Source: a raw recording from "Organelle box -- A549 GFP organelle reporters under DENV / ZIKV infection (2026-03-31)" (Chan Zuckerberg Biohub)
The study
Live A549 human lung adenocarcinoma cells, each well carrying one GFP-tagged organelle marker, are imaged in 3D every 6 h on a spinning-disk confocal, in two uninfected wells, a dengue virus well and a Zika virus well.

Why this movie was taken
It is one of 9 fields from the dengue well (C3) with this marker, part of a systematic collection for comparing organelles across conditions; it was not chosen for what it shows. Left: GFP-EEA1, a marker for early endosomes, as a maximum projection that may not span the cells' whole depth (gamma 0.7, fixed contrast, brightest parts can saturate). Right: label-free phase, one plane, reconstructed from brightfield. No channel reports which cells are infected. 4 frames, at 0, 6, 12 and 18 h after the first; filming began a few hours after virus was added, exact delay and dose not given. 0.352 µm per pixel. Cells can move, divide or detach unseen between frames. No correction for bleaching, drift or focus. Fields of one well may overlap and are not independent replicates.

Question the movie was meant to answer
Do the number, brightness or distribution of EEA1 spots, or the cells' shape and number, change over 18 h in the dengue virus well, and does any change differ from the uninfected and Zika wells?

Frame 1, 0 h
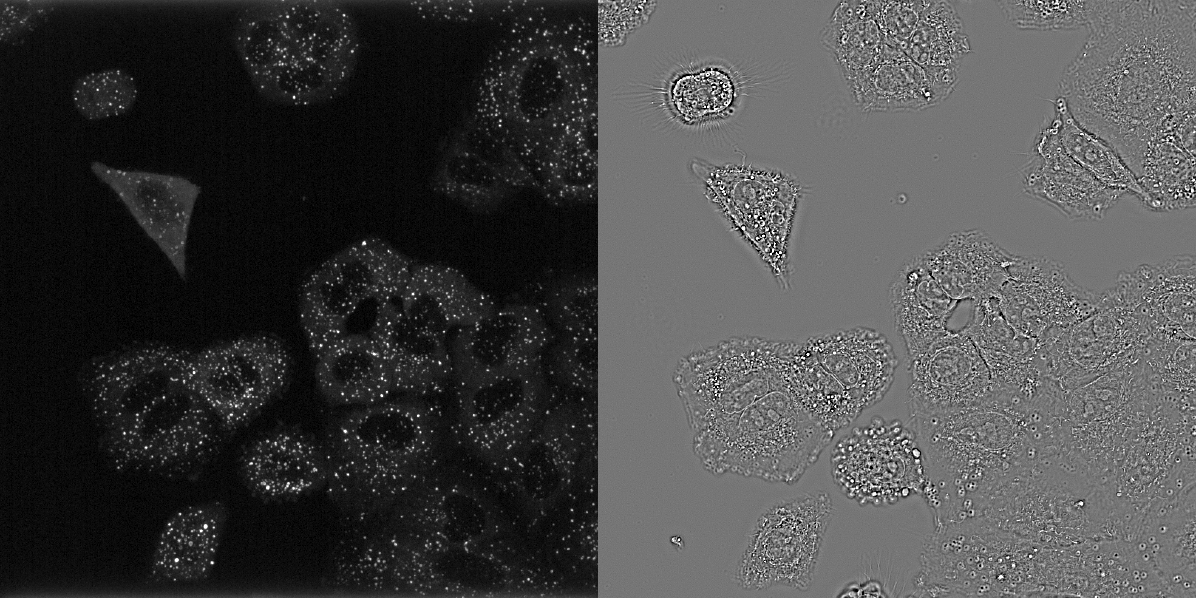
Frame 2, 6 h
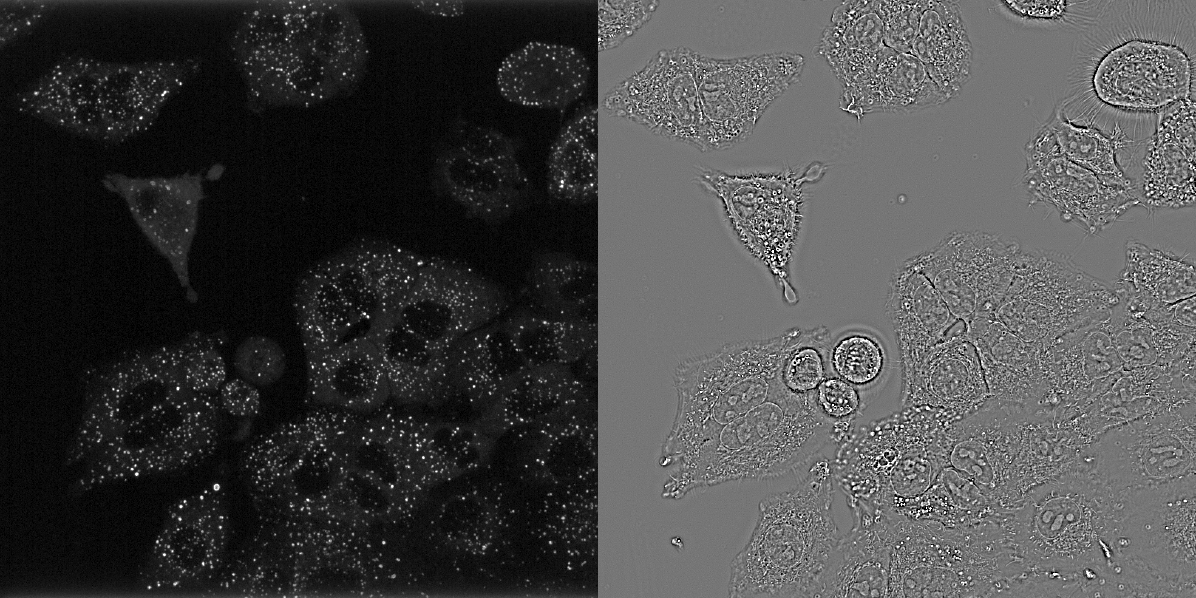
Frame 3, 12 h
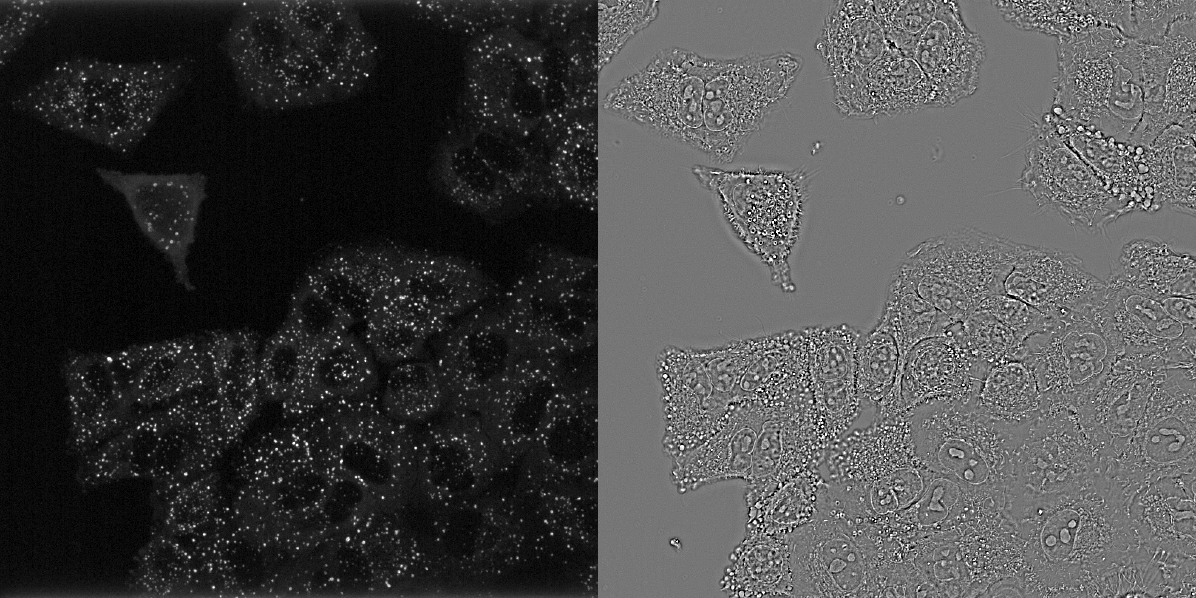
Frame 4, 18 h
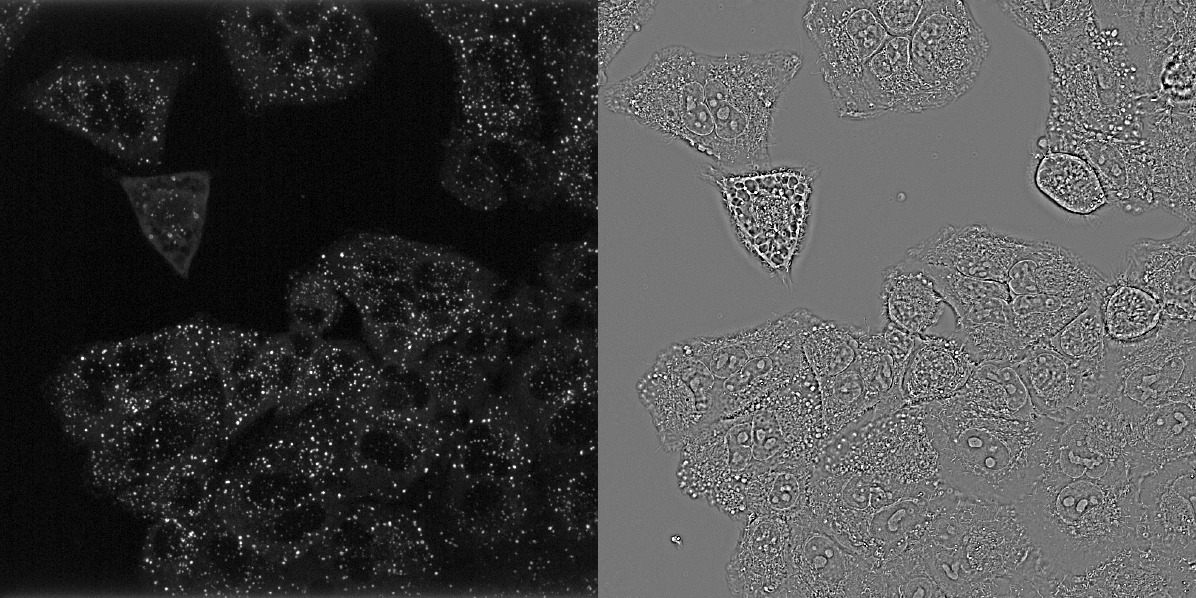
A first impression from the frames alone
Cell with high EEA1 haze passes through dimming, brighter puncta, then vacuolation and tail withdrawal. Seen: this cell starts with far more diffuse EEA1 and fewer distinct puncta than its neighbours. Its haze is dimmer at 6 h, its detectable puncta are brighter but not more numerous at 12 h, and at 18 h it is packed with phase vacuoles, with voids in the haze and a few larger EEA1 bodies. Known: EEA1 needs Rab5-GTP and PI3P to bind membrane, and disturbed PI3P or PI(3,5)P2 handling can swell endolysosomes. Inference: a defect in early endosome recruitment or maturation may precede vacuolation. Marker overexpression, general stress or infection could also explain it, and it is one cell that looked abnormal from the start.

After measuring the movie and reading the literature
One cell hazy with endosome marker grows vacuoles
One cell in a dengue-exposed well, unusual from the first frame because its early-endosome marker was mostly diffuse with few bright dots, filled with vacuoles between 12 and 18 h; no sharp rim of the marker was found around them, but one cell cannot show whether the haze and the vacuoles are linked.

Untested first: what the vacuoles are, whether the cell was infected or dying, and how the signal is arranged in depth. None can be settled from one projected GFP channel and one phase plane.

What is seen is one A549 cell. At 0 h its diffuse GFP-EEA1 is 2.4 times that of the neighbouring island, while spot energy per area is less than half. EEA1 works by docking on early endosomes, so this cell has plenty of marker but little in bright spots. Haze falls mainly before 6 h, more than in neighbours. Bright spots stay at about half the expected number or less. The 12 h brightening is weak.

Between 12 and 18 h the cell fills with smooth phase-dark vacuoles: 1, 1, 0 and 14 detected (seen). GFP is lower over them, 47 against 58 +/- 4.3 for shifted masks. No sharp EEA1 rim was found over the 14 pooled vacuoles. This is not proof of absence: signal has a broad maximum 3-6 pixels out and falls to 59 farther away, where the nucleus may contribute, and the test had no positive control. Enlarged EEA1 bodies were present before 18 h.

Projection matters. A tall cell offers more slices from which to pick a maximum, which could raise haze, and spots outside the projected depth would be lost. Projection could also blur or hide a rim. It is unlikely to have made the vacuoles, which phase shows independently. Undetected divisions or moves in 6 h gaps are possible, though shape and position identify this isolated cell.

It repeats in 0 of 5 other movies by detector (at most 4 clustered, against 12), though a small dark group in DENV_1 escaped it. A hazy DENV_7 cell did not vacuolate while followed by eye, but it was punctum-rich overall and its disc measurements are uneven. Two milder DENV_1 cells did not vacuolate, yet one was not punctum-poor at 0 h. None is a true match, so haze as a forerunner remains 1 of 1 and untested.

I commit at about 50% to late vacuolation of a compartment other than EEA1-bearing early endosomes in a cell already abnormal at 0 h; stress is inferred. The nearest opened paper, PMC3146493, shows toxin-induced vacuoles without EEA1 enrichment. What is left as new is only the order of events in one cell. No source paper or result was found. The useful next step is raw z-stacks of all EEA1 fields, with LAMP1, ER, dextran and infection labels.

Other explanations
These overlap.
(a) Poor EEA1 recruitment or disturbed PI3P/PI(3,5)P2 causes the vacuoles, about 15%. For: low spot energy with high total GFP, before vacuoles. Against: no matched second case. In PMC6150535 PIKfyve block raised PI3P, and preventing its vacuoles went with less EEA1 recruitment, which does not fit low recruitment as the driver. A PI(3,5)P2 fault in late endosomes stays open.
(b) Marker overexpression causes them, about 10%. For: mean GFP 1.6 times the island at 0 h. Against: in PMC3673817 EEA1 overexpression clustered and enlarged EEA1 vesicles; a hazy DENV_7 cell, followed by eye, did not vacuolate. Against that comparison: the disc used on it at 6 h lay on a punctum-poor patch (spot energy 4.5), and dense puncta may inflate its haze at 0 and 12 h.
(c) Dengue cytopathic effect, about 15%. For: dengue well, late onset. Against: no infection readout, 0 of 2 other dengue fields show it, abnormal at 0 h.
(d) Focus or projection artefact as the whole explanation of the vacuoles, about 3%: GFP is reduced at the phase vacuoles. The remainder is undetermined.

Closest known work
Nearest opened: PMC3146493 (EEA1 passages). CARDS-toxin vacuoles carry Rab9 and LAMP, with EEA1 dispersed and not selectively on them. Same: vacuoles without evident EEA1 enrichment. Differs: toxin treatment, stained fixed cells, vacuole identity established. What is left here is only the live order in one cell: diffuse EEA1 first, vacuoles later.
PMC6150535 (opened in part): PIKfyve inhibition, translucent vacuoles, raised PI3P; drug-treated cells.
PMC3673817 (opened in part): EEA1 overexpression enlarges endosomes; Ub-EEA1 gives giant EEA1-positive vacuoles.
PMC9267113 (opened, no match for EEA1/LAMP/Rab7; abstract): drug-induced vacuolation with methuosis in A549.
PMC8121593 (opened in part): dengue exposure vacuolates blood monocytes, linked to TNF.
PMC9555206 (not opened): Zika-induced vacuoles in neural progenitors, called a sign of paraptosis. PMC7508361 (not opened): lead only.

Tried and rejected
Focus change as the whole cause of the vacuoles: unlikely, GFP is lower there. Bleaching as the whole cause of haze loss: unlikely, the cell lost about 49% and the island about 24%. Compact shape as the whole cause of haze: a compact cell at upper left had haze 52 and normal spot density at 0 h, so shape may give part of it. Puncta change from 66 to 30 to 45 at threshold 30: not kept, since counts at >=60 stay 21-26.
Not usable: coarse phase-texture score (also high on debris and granular cells); noise estimate in a check (returned 'inf'); DENV_1 frames 3-4 and DENV_7 discs in a check (positions approximate). DENV_1 disc A at 0 h had spot energy 10.6, close to neighbours, so it is not a good punctum-poor match.
Some movies appeared already decoded in the data folder and were not used, to respect the limit of five. No further test was run for this revision, as the call allowance was spent.

